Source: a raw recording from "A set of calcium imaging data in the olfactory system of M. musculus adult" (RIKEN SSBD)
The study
The authors use two-photon GCaMP imaging in living adult mice at several stages of the olfactory system (sensory neuron cell bodies, their axon terminals in glomeruli, mitral/tufted cells) and compare activity during nasal airflow and during odors at several dilutions.

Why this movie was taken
It is one trial of a series with guaiacol or acetophenone under periodic or continuous airflow. Here the file label is read as guaiacol 1:1000 with continuous airflow instead of artificial sniffs; the odor itself may be pulsed. The tissue is olfactory bulb, inferred to be mitral/tufted dendrites in glomeruli; GCaMP variant not recorded. Both panels show the same 509 x 24 µm strip (0.66 µm per pixel). Top: gray fluorescence, lightly smoothed. Bottom: dF/F against the mean of 47-52 s, blurred by 4 µm: black no change, red +30%, yellow +80%, white +150% or more, blue -25%, cyan -50%. There are 207 frames, 0.106 s apart, each the mean of 3 scans, from 47.0 to 68.8 s of a 76 s recording. Stimulus times are not recorded; odor onset near 54 s is inferred from other trials. No motion, bleaching or detector offset correction. It was not chosen for its content and may be uneventful.

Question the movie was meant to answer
Does fluorescence along the strip change around the inferred odor time under continuous airflow, and if so where, when and in which direction?

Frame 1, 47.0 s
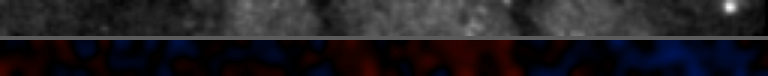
The strip most likely crosses the glomerular layer of the olfactory bulb. In each glomerulus, axons of sensory neurons sharing one odorant receptor release glutamate onto the apical dendrites of mitral and tufted cells, while periglomerular and short-axon cells inhibit the terminals and dendrites. GCaMP, probably in the mitral/tufted dendrites, reports calcium that enters during synaptic drive and spiking. Three patches of brighter neuropil, roughly 60 to 115 µm across, fit neighbouring glomeruli, and the dark gaps between them fit periglomerular borders or vessels. A compact bright body about 10 µm wide beyond the last patch could be a soma with high resting calcium or strong expression.

Airflow itself can drive these circuits, because many sensory neurons respond to mechanical stimulation in other work. Continuous flow removes the sniff rhythm, so the trial asks whether guaiacol, expected near 54 s, excites or suppresses glomeruli against that steady drive.

The circuit now appears to be at baseline. The large middle glomerulus sits slightly above its 47–52 s mean, and tissue from the next glomerulus toward the bright body sits slightly below. These weak differences probably reflect ongoing activity or noise, and one frame cannot show a rhythm.

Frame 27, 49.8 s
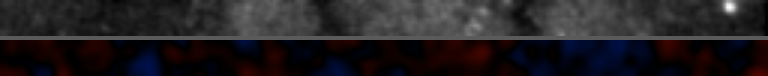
The neuropil between the third glomerulus and the bright body shows a brief calcium rise well before the expected odor. It sits as much as 10% below its mean at 47.5–47.7 s and near it at 48.4 s, then climbs to nearly +25% by 48.7 s across about 65 µm. It is back at baseline by 49.0 s, and a weaker rise of under 10% follows at 49.2–49.5 s. The fast rise and fall, over within about 0.4 s, fit a short spontaneous burst in dendrites sharing this region, probably driven by airflow or local network activity. Because the region is dim, the absolute change is small. Sideways brain movement is negligible here, and the adjacent glomerulus does not rise at the peak, so movement is an unlikely cause.

This burst falls inside the 47–52 s reference, so part of the slight deficit noted here at 47.0 s probably comes from a raised mean, not suppression. The first two glomeruli stay within a few percent of their means. The third swings by up to about 8% as a whole, so its flicker is probably real spontaneous activity in its tufts, but it shows no sustained change.

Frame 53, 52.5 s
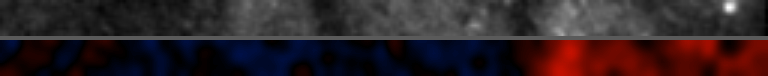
The third glomerulus and the dim neuropil beyond it now fire together, before the expected odor. Between 52.1 and 52.5 s calcium climbs from baseline to roughly +25% at the near edge of the third glomerulus, with a weaker rise across the rest and into the tissue around the bright body. That body shows little relative change, and the first two glomeruli sit slightly below their means, so brain movement is a less likely cause than a local burst.

The two regions are probably separate units. The dim neuropil rises alone at 51.6 s, to nearly +20%, while the third glomerulus dips, and is back near baseline by 52.1 s. This repeats the burst near 48.8 s and suggests recurring dendritic activity, possibly in a weakly labelled neighbouring glomerulus.

Joint activation at 52.5 s could reflect shared airflow drive or lateral excitation through local interneurons. An odor onset earlier than inferred remains possible; whether the rise persists will help decide.

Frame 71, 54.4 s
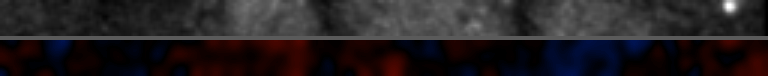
The burst that joined the third glomerulus to the dim neuropil beyond it does not last, which argues against an odor response beginning at 52.5 s. Most of the calcium signal is gone by 52.8 s, and both regions are near or slightly below baseline by 53.5 s. So brief a signal fits a short volley of dendritic spikes ending as calcium is cleared, rather than maintained receptor input.

The third glomerulus then rises again alone, to about +10% at 53.6 s, and stays raised by roughly 5% until 54.2 s while the dim neuropil reaches only a brief +6%. It falls to slightly below its mean within one frame, by 54.3 s. Its two halves move together through such swings, so they are more likely spontaneous activity of the whole glomerulus than noise. One drop is not evidence of inhibition, and the two regions usually fire independently.

The first glomerulus is weakly raised at 53.5 and 54.4 s but not consistently between. At the inferred odor time, no glomerulus shows a sustained response, so guaiacol may not yet have reached the epithelium or recruited these units.

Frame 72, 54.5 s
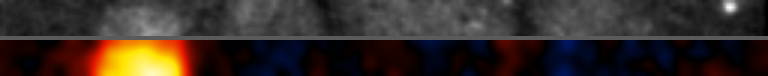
A previously silent glomerulus abruptly switches on, about 30 µm outside the first glomerulus on the side away from the bright body. Its neuropil is dim and near baseline at 54.4 s. One frame later, calcium averages about +80% across a patch nearly 60 µm wide and exceeds +100% at its core. The tissue itself now shines as brightly as its neighbours, so a low baseline alone does not explain the jump. The strip therefore holds at least one more glomerulus than the three I counted from resting brightness.

The timing fits guaiacol arriving, with sensory axons of one receptor type releasing glutamate together. So steep a rise across the whole patch suggests a synchronized dendritic burst, probably helped by glutamate spillover and gap junctions among mitral/tufted cells. The other glomeruli stay within their flicker, which argues against brain movement and shows no lateral inhibition yet. A spontaneous burst remains possible; persistence will help decide.

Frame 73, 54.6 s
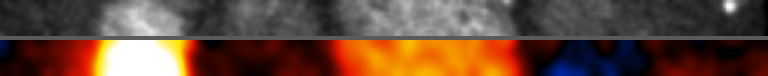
A second glomerulus joins about 0.1 s after the first responder, making guaiacol arrival much more likely than a local spontaneous burst. The large middle glomerulus goes from near baseline at 54.5 s to roughly +50 to +65% across nearly its full 120 µm. The first responder meanwhile passes +150%, the top of the scale, so its calcium is still climbing.

The smaller glomerulus between them shows only a faint rise, so activity is not simply spreading through neighbouring tissue. More likely, sensory axons of two receptor types drive their own mitral/tufted tufts in parallel. The one-frame lag would fit a receptor with lower guaiacol sensitivity reaching threshold later as odor builds up, although differences in odor access, local inhibition or GCaMP level could also produce it.

The third glomerulus stays slightly below its mean, as it was before the middle one fired, and within its flicker, so this is not yet evidence of lateral inhibition.

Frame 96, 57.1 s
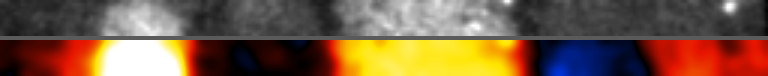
Guaiacol now drives two glomeruli in a regular train of waves. The first responder peaks near +200%, off the top of the scale, at 54.7, 55.4, 56.0, 56.5 and 57.1 s, and falls to +80–100% between. The large middle glomerulus follows within about 0.1 s, swinging from about +30% to +110%. The spacing averages 0.6 s, the artificial sniff period used elsewhere in this series, and neither glomerulus showed this rhythm before odor. Odor is therefore very probably being pulsed, each pulse recruiting both sets of tufts, which nearly relax before the next. Free breathing or network bursting would hardly keep that period.

The glomerulus between them cycles too, dropping to about -15 to -20% roughly 0.1 s after each middle peak and returning near baseline in the troughs. The third is suppressed from about 55.2 s, its core near -15% while the responders are high and near baseline when they fall. This opposite phase fits lateral inhibition through short-axon and periglomerular cells. Odor suppression of the receptor neurons is an equal candidate, because suppressed mitral/tufted calcium in other work nearly always came with reduced glutamate input [PMC8059884].

The dim neuropil near the bright body joins as well. It rises from 54.7 s and stays above +10%, with peaks near +35% at 56.1 and 57.0 s, so guaiacol probably gives it a weaker, tonic drive on which its bursts ride.

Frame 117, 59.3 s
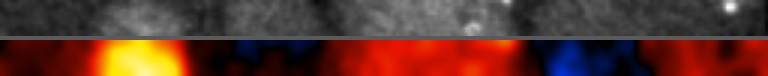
Guaiacol keeps driving both responders in step, one wave every 0.6 s. The first responder swings between about +85–100% and +200%, and the large middle glomerulus between about +30% and +100%. The fall to about +85% and +30% at 59.3 s is as deep as the earlier troughs and comes on time, so it shows the gap between odor pulses rather than the end of odor. The middle glomerulus's peaks slip slowly from about +110% to +97%, which hints at mild receptor adaptation or growing inhibition.

The third glomerulus stays suppressed, its core near -15% when the first responder peaks and nearer -5 to -10% in the troughs. This opposite timing supports lateral inhibition, or receptor suppression that follows the same pulses, and argues against focus drift. The glomerulus between the responders reaches about -15% at 57.3–57.4, 57.8–57.9, 58.5 and 59.1 s, each just after a middle peak, and recovers to baseline or slightly above in the troughs. Inhibition arriving about 0.1 s behind its neighbours' activity would produce this sequence.

The dim neuropil stays above about +15% throughout, peaking near +45% at 58.9 s, which supports weak sustained drive beneath its bursts.

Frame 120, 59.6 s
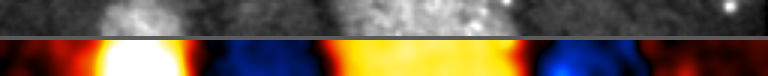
The next guaiacol pulse arrives on schedule, lifting both responders within 0.3 s. The first responder climbs from about +85% to +160% in one frame and on to nearly +190%. The large middle glomerulus takes longer, passing about +50% at 59.4 s and +84% at 59.5 s to reach nearly +95%. This repeats the order at onset, fitting a new wave of receptor input that recruits the first responder's mitral/tufted tufts slightly faster.

The glomerulus between them rises faintly, to about +10% at 59.4 s, then falls to about -10% by 59.6 s. Brief recovery followed by delayed inhibition through short-axon and periglomerular cells could produce this sequence, which has accompanied each wave. The third glomerulus's core deepens to nearly -20%, again opposite the responders. The dim neuropil fades from roughly +20% to just under +10%, its lowest since it joined the response but still above its pre-odor level, so its drive is weakest while the responders are most active here.

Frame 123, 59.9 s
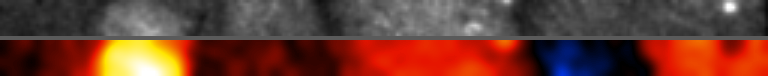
The two guaiacol responders lose drive again just after the 59.6 s wave, while their neighbours gain calcium. The first responder falls from nearly +190% to just under +100% by 59.8 s and recovers slightly by 59.9 s. The large middle glomerulus holds near +80% until 59.7 s, then drops to about +50% and +30%. The same fall has followed every wave, so it shows dendritic firing pausing between odor pulses, with calcium cleared and the indicator following within about 0.2 s. Movement is not needed to explain it: the tissue barely shifts sideways and the neighbours change the opposite way.

The glomerulus between the responders deepens to about -15% at 59.7 s, then rises to about +10%. Release from delayed lateral inhibition fits this. The third glomerulus recovers only partly, to roughly -10% at its core, again opposite the responders. The dim neuropil climbs steadily to about +40% in this trough, yet it also peaked at 58.9 s while both responders were high, so its bursts follow the odor pulses only loosely.

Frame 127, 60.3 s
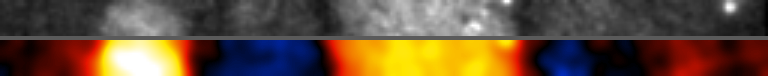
Guaiacol drives its tenth wave through both responding glomeruli, on the same 0.6 s schedule. In one frame the first responder jumps from about +105% to +180%, and the large middle glomerulus from about +30% to +70%. The middle one needs until 60.1–60.2 s to reach roughly +90%, and both ease by 60.3 s. The first responder again leads slightly. So constant a period over ten waves points to pulsed odor delivery rather than residual breathing or network bursting.

The glomerulus between them stays near +10% as the wave begins, falls from 60.1 s and reaches about -10% by 60.2 s. That lag repeats the sequence in the earlier waves and strengthens the case for delayed inhibition, although slow calcium clearance could add to it. The third glomerulus's core deepens sooner, to nearly -20%, then partly recovers as the responders ease, which fits lateral inhibition or receptor suppression tied to the same pulse.

The dim neuropil decays steadily from about +40% to just over +15%, ending another burst without reaching baseline.

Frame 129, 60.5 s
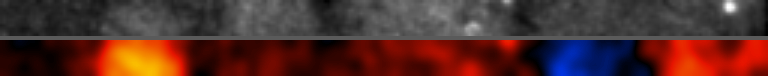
Both guaiacol responders lose drive again, and this is the deepest trough noted since onset. Between 60.3 and 60.5 s the first responder falls from above +150% through about +100% to +65%, while the large middle glomerulus drops from about +75% to +35% and then roughly +15%, almost baseline. Its tufts have probably nearly stopped firing, through a gap in receptor input or strong inhibition. Odor may be ending, but earlier dips rebounded, so the next wave will decide.

The glomerulus between them recovers from about -15% to +10%, repeating the rebound near 59.9 s and supporting release from delayed inhibition. The third glomerulus stays near -20%, and its suppression widens even as the responders fall. This weakens simple lateral inhibition tracking their activity; slower inhibition or odor suppression of its receptor neurons could explain it.

The dim neuropil climbs again to about +35–40%, roughly 0.6 s after its last peak, so it may now follow the same rhythm in opposite phase.

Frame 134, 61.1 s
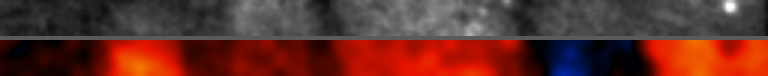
The strong guaiacol wave does not return this time, so odor drive is probably ending, about 6 s and ten waves after onset. The next wave was due near 60.7 s on the 0.6 s rhythm. Instead the first responder only pauses near +55%, its core at about +65%, from 60.5 to 60.8 s, then declines to about +35% by 61.1 s. This pause and gradual fall fit a weak last trace of odor plus calcium clearance.

The large middle glomerulus instead climbs slowly from about +15% to +25%, without its earlier steep recruitment. It may be receiving weak residual input or losing inhibition. The glomerulus between the responders stays at about +10–15%, slightly above its pre-odor level, with no delayed dip, which fits release from inhibition once the waves stop. The third glomerulus loses part of its suppression, leaving a core near -10% with surroundings near baseline.

The dim neuropil dips to about +20% at 60.7 s, then rises to over +40% by 61.1 s. It does so although no new wave reaches the responders, so its bursts do not depend on each odor pulse.

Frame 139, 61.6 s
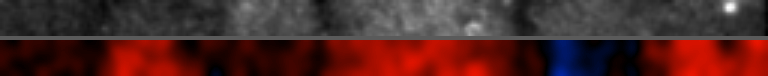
The guaiacol response keeps winding down, with no new strong wave for over a second since the last one eased. The first responder declines fairly smoothly from about +35% to +20%, as expected when receptor input fades and dendritic calcium and GCaMP signal clear. The large middle glomerulus does not follow it: calcium eases only to roughly +20% by 61.4 s and stays there. Its mitral/tufted tufts may still receive weak input from lingering odor or renewed airflow drive.

The third glomerulus is still suppressed at its core, on its side toward the middle glomerulus, but unevenly: it eases to within about 5–10% of baseline at 61.2–61.3 s and returns to nearly -15% at 61.4 s. Some suppression therefore outlasts the strong responses, which favors slow inhibition or persistent receptor suppression over inhibition tracking its neighbours moment by moment.

The dim neuropil peaks near +45 to +50% at 61.2–61.3 s, then halves by 61.5 s. This burst, as large as any during odor, comes after the responders' waves have stopped. The neuropil probably receives a slowly building drive of its own that outlasts the odor pulses.

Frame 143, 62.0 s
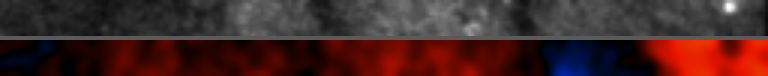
The two guaiacol responders have now nearly returned to baseline, which strengthens the case that odor drive has ended. The first responder falls from about +20% to +10% by 61.9 s, then levels off. The large middle glomerulus holds just above +20% until 61.8 s, then eases to about +13%. No steep recruitment interrupts either decline, so the mitral/tufted tufts are probably clearing residual calcium, with any lingering odor or airflow input now weak.

The dim neuropil near the bright body behaves differently: it climbs to about +35% at 61.7 s and stays near +30% through 62.0 s. It has not been back to baseline since the first odor waves, so this is a continuing after-response rather than a new burst. Lingering odor at its receptors, slow excitation within its tufts or release from inhibition could maintain it. The bright body again shows little relative change.

The third glomerulus comes close to baseline at 61.7 s, then slips to about -8% at its core, so its suppression is easing but still outlasts the responders' strong activity.

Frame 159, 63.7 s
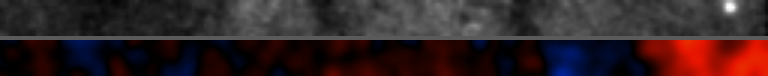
The two guaiacol responders finish returning to baseline. The first responder falls from about +10% to within its flicker by about 62.6 s. The large middle glomerulus takes longer, still above +10% at 63.2 s and about +3% by 63.7 s. Its slower tail fits weak residual receptor input or slow calcium clearance in the tufts. No new wave appears, so odor drive has very probably ended.

The third glomerulus sheds most of its suppression. Its core swings between about -10% and baseline, is within a few percent of baseline at 63.2–63.6 s, and dips again at 63.7 s. With the waves gone, the remaining dips are about as large as its pre-odor swings, so they may be resumed spontaneous activity around a slightly lowered level. Lingering receptor suppression or long-lasting inhibition could lower it.

The dim neuropil stays raised at about +25–40%, apart from a dip to roughly +16% at 63.1–63.2 s. Before odor it returned to baseline between bursts; since the first odor waves it has not. Guaiacol therefore probably left its mitral/tufted tufts with a stronger tonic drive. In other work some mitral/tufted glomeruli receive tonic glutamate input with an odor, instead of input locked to each inhalation [PMC8059884], though why it outlasts the pulses here is unknown.

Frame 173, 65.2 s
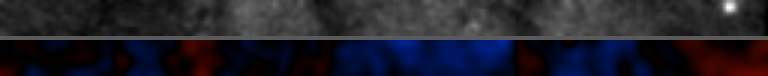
The middle glomerulus, which responded strongly to guaiacol, now slips below its pre-odor calcium level. From a few percent above, it reaches baseline by 64.1–64.5 s. A weak deficit appears first on its side toward the third glomerulus, then spans nearly the whole glomerulus at about -5 to -7% by 65.0–65.2 s. Its tufts may be getting less airflow-driven input because their receptor neurons adapted to the odor, or they may be under slow inhibition after strong firing. The change is small, so slow drift or bleaching could contribute; the first responder shows at most a 2–3% undershoot.

The dim neuropil loses its raised drive in steps: about +17–26% from 63.9 to 64.5 s, a drop to +10% at 64.7 s, a rebound to +20% at 64.8 s, and almost baseline by 65.2 s. The after-response to odor is fading, and its bursts ride on a falling level.

The third glomerulus's core fluctuates between about -10% and slightly above baseline, reached at 64.2 and 64.9 s. Its suppression has mostly gone, and these returns argue against steady drift as its cause.

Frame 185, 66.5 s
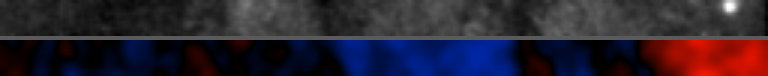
The dim neuropil near the bright body bursts on, with strong guaiacol drive long over. Its calcium jumps to about +20–25% at 65.4 s, halves by 65.6 s, rises again at 65.8 s, ebbs to just under +10% by 66.0–66.3 s, then reaches over +20% at 66.5 s. These swings match its pre-odor bursts in size, but they ride on a level that averages about +15%, so its mitral/tufted tufts are firing brief volleys again on top of a lingering odor after-effect. The bright body changes less than the neuropil in the earlier bursts but seems to rise with it at 66.5 s; a soma joining the volley could explain this, though blurring mixes the two signals.

The large middle glomerulus does not share these bursts. Its deficit persists and deepens slightly, to about -8 to -12%, which favors slow inhibition or adapted receptor input over random flicker, though drift or bleaching remains possible. The first responder shows only a faint undershoot. The third glomerulus is mostly within flicker by 66.5 s, so its suppression has largely eased.

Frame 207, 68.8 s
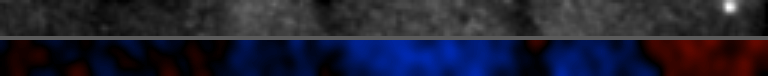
The guaiacol-activated middle glomerulus stays below its pre-odor calcium level, near -12%, with no clear recovery. The deficit probably follows from guaiacol itself: it returns in a repeat guaiacol trial, but not after acetophenone, which excited the same glomerulus nearly as strongly. Bleaching or drift would hardly spare the acetophenone trials. Its tufts are probably under slow inhibition or receive less airflow-driven input from adapted receptor neurons. The first responder is back within its flicker, so the after-effect is not shared by both.

The dim neuropil keeps bursting irregularly. It eases from about +20% to +10% by 67.0–67.2 s, rises to nearly +30% at 67.5 s, falls to baseline at 67.9 s, rebounds to over +20% at 68.1 s and fades to about +10%. The bursts keep no fixed period and outlast the odor, which suits airflow or local network drive. Their average is still about 15% above the pre-odor level, as in the repeat guaiacol trial. The bright body changes less than the neuropil around it, so whether it joins these volleys remains open.

The third glomerulus returns to about -10% at its core by 68.8 s, within the range of its earlier swings. The glomerulus between the responders ends slightly below baseline, too weakly to call inhibition.

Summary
In each glomerulus, sensory axons sharing one odorant receptor excite mitral/tufted tufts, while local interneurons inhibit axons and tufts. GCaMP, probably in the tufts, reports the resulting calcium. Before odor, two glomeruli stayed flat, while the third and the dim neuropil near the bright body burst spontaneously and independently. At 54.5 s a dim, silent glomerulus switched on, reaching about +200% by 54.7 s; the large middle glomerulus joined at 54.6 s. Guaiacol drove both, probably through different receptor types, in ten waves exactly 0.6 s apart until about 60.3 s, very probably because the odor was pulsed. The glomerulus between them fell to -10 to -20% about 0.1 s after each middle peak, and the third glomerulus's core fell to about -15%, both in roughly opposite phase to the responders. The dim neuropil rose more slowly from 54.7 s, to about +45%, and stayed raised after odor. The first responder reached baseline by about 62.6 s and the middle one by about 64.3 s, before sinking to about -12%.

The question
The movie answers clearly that fluorescence changes, where, when and in which direction. Near the inferred odor time, two glomeruli are strongly excited (54.5 and 54.6 s) and follow a 0.6 s rhythm for about 6 s. The dim neuropil gains a weaker, sustained excitation. The third glomerulus is suppressed until about 61 s and then mostly recovers, and the one between the responders is inhibited after each wave. The middle one ends below baseline (68.8 s). A repeat guaiacol trial shows the same pattern, and two acetophenone trials on the same strip give a different one, so odor identity, not movement or bleaching, sets these changes. Before odor, continuous airflow produces no 0.6 s rhythm in the responders, whereas under periodic airflow the middle glomerulus follows the air at that period. Stimulus times are not recorded and no blank trial was examined, so a pulse in airflow accompanying each odor pulse cannot be excluded.

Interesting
1. The responders keep a 0.6 s period under nominally continuous airflow, the same period as the artificial sniffs in this series. Odor pulses almost certainly set it, since free breathing or network bursting would not match so exactly. The first responder leads the middle one by about 0.05 s with guaiacol in both trials but not with acetophenone, so the order probably depends on how each receptor handles the odor rather than on fixed GCaMP or access differences. Record the odor valve and concentration, and vary dilution.

2. Suppression takes two forms: a cycle in the glomerulus between the responders and in the third, and a lasting undershoot of the middle one. Lateral inhibition fits the cycles, but in other work suppressed mitral/tufted calcium was nearly always matched by reduced glutamate input [PMC8059884], so receptor suppression is an equal candidate. The undershoot repeats with guaiacol and is absent after acetophenone, which makes slow odor-specific inhibition or adaptation likelier than drift. Image sensory terminals and tufts together, block GABA receptors locally, and lengthen recordings.

3. The dim neuropil follows guaiacol almost tonically, outlasting it, but follows the pulses strongly with acetophenone. The same glomerulus can be tonic for one odor and inhalation-locked for another in other work [PMC8059884]. It is probably a weakly labelled glomerulus whose spontaneous bursts ride on this drive; its identity and the cause of the long tail are guesses. Vary the dilution, stop the airflow, and trace the tufts to their parent cells.

